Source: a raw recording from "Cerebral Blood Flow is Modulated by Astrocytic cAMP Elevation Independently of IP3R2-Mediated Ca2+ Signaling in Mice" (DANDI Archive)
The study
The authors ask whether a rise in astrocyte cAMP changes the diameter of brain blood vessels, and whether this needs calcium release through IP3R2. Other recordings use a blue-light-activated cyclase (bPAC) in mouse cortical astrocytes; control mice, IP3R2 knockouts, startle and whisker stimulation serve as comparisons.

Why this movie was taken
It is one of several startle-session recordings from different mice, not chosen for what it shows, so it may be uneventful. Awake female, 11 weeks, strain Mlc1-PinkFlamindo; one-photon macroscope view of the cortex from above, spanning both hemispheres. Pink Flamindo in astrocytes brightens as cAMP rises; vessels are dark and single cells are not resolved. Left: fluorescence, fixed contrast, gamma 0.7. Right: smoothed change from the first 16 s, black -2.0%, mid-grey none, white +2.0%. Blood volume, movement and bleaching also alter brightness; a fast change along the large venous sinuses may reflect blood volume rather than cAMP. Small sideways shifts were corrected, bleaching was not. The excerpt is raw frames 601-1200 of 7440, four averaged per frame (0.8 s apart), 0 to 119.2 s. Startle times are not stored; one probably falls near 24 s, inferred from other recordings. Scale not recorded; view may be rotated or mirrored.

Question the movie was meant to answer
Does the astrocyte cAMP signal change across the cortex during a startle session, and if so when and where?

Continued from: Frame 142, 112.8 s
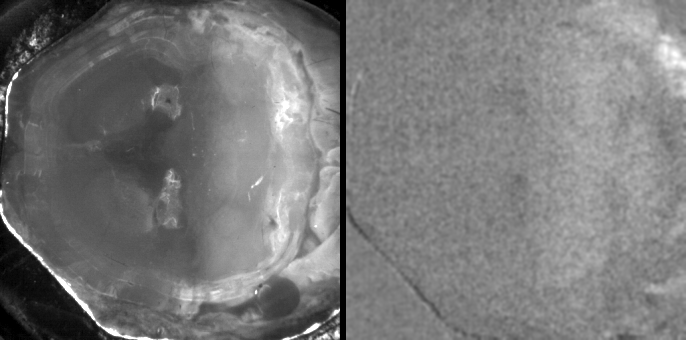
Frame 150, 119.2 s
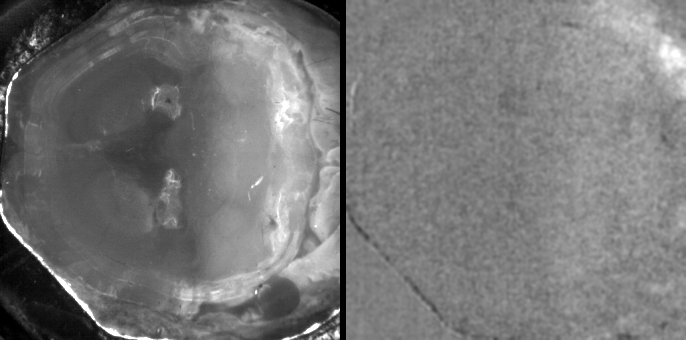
The tissue behind the sinuses is probably losing its second small rise. The Pink Flamindo lift stays near 0.5% above reference through 116.0 s, then drops to 0.3% by 119.2 s, still over 0.4% above its level before the startle. Phosphodiesterases could be lowering astrocyte cAMP again. However, the darker cortex also slips by about 0.1%, to the level it held before the startle, so a shared influence such as returning blood volume probably contributes. This weakens the case for a second cAMP response, which never grew beyond the earlier wavering.

Across the session, the best candidate for astrocyte cAMP remains the diffuse plateau that began to climb about 7 s after the probable startle, peaked behind the sinuses some 18 s after it and faded over tens of seconds. The fast, vessel-shaped changes fit venous blood better. The darker cortex shared the plateau weakly, and much of its weakness is background dilution, so the response need not stop at the sinuses. Because blood volume could produce a diffuse rise of this size, this movie alone does not establish a startle-driven cAMP response.

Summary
Astrocytes link noradrenaline to blood vessels. In other work, noradrenaline raises astrocyte cAMP through beta receptors, Gs and cyclase, while phosphodiesterases lower it, but brief air-puff startles raised calcium without a significant cAMP rise (PMC6981284). Here Pink Flamindo pools many astrocytes, and blood and movement alter the same light.

Until 22.4 s the signal stayed near rest, apart from brief brightenings at 1.6 to 2.4 and 9.6 to 11.2 s, probably from blood and movement. At 23.2 s the mouse probably moved abruptly. A vessel-like band peaked at 24.8 s and vanished by 27.2 s, most likely as the transverse sinuses lost and regained blood; the rest of the brain brightened with it and fell back by about 29 s. A slower, V-shaped sinus brightening built up from about 29 s, peaked near 35 s and had largely faded by 44.8 s.

A diffuse rise began near 31 s, peaked behind the sinuses at 0.9% near 41.6 s, held at 0.6 to 0.8% to about 63 s, and was still about 0.5% at 75.2 s. The darker cortex shared it at 0.1 to 0.3%. This is the best candidate for astrocyte cAMP. A second lift began at 94.4 s, before a brief movement at 96.8 s, grew at 103 to 108 s along with a weak V, and was fading by 119.2 s.

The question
This movie answers the question only partly. A slow, diffuse rise did follow the probable startle, beginning about 7 s and peaking about 18 s after it, and lasting some tens of seconds. It was strongest behind the sinuses, but the darker cortex also stayed 0.2 to 0.4% above its pre-startle level from about 33 to 75 s. Background light dilutes the darker cortex; if the darkest surroundings represent it, the plateau is roughly 2.5% behind the sinuses and 1.2 to 1.6% in front, so it is widespread and graded. Recordings from four other mice also show a rise by about 42 s, larger in raw terms behind the sinuses than in front. The time course fits cAMP, but it is not proven: the climb began with the slow sinus brightening, inert GFP can brighten by about 1% from blood-vessel changes (PMC12119086), and the brightest tissue may be midbrain or cerebellum. The fast changes at 23.2 to 27.2 s and the V at 30.4 to 36.8 s fit movement and venous blood better. With no stored startle time and only one strong event, causation is unproven.

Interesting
1. The sinuses brightened twice, quickly at 24 to 26 s and slowly at about 30 to 42 s, and weakly again at 103 to 108 s after another movement. This could reflect a venous pressure swing followed by reduced outflow after arterial constriction. I am confident of the phases, but not of their causes. Respiration recording, blood-flow imaging and reflectance at haemoglobin wavelengths would test this.

2. The plateau was weighted toward the tissue behind the sinuses more than the fast brightenings were: the darker cortex showed about a third of its raw size, against about half for most of the brief transients. Bergmann glia or midbrain astrocytes might respond more than cortical ones, or their vessels might. The straight border is probably optical, because the rise is continuous across it once background is removed. Confidence is low to moderate. Histology, a cAMP-insensitive sensor mutant and beta-receptor block would help.

3. The brief brightenings at 1.6 and 9.6 s were not followed by a sustained rise, and the late lift preceded the movement at 96.8 s. Noradrenaline release may need to pass a threshold, or slow blood-volume fluctuations may dominate. Confidence is low. Pupil and motion tracking with a noradrenaline sensor, over many trials, could separate these.

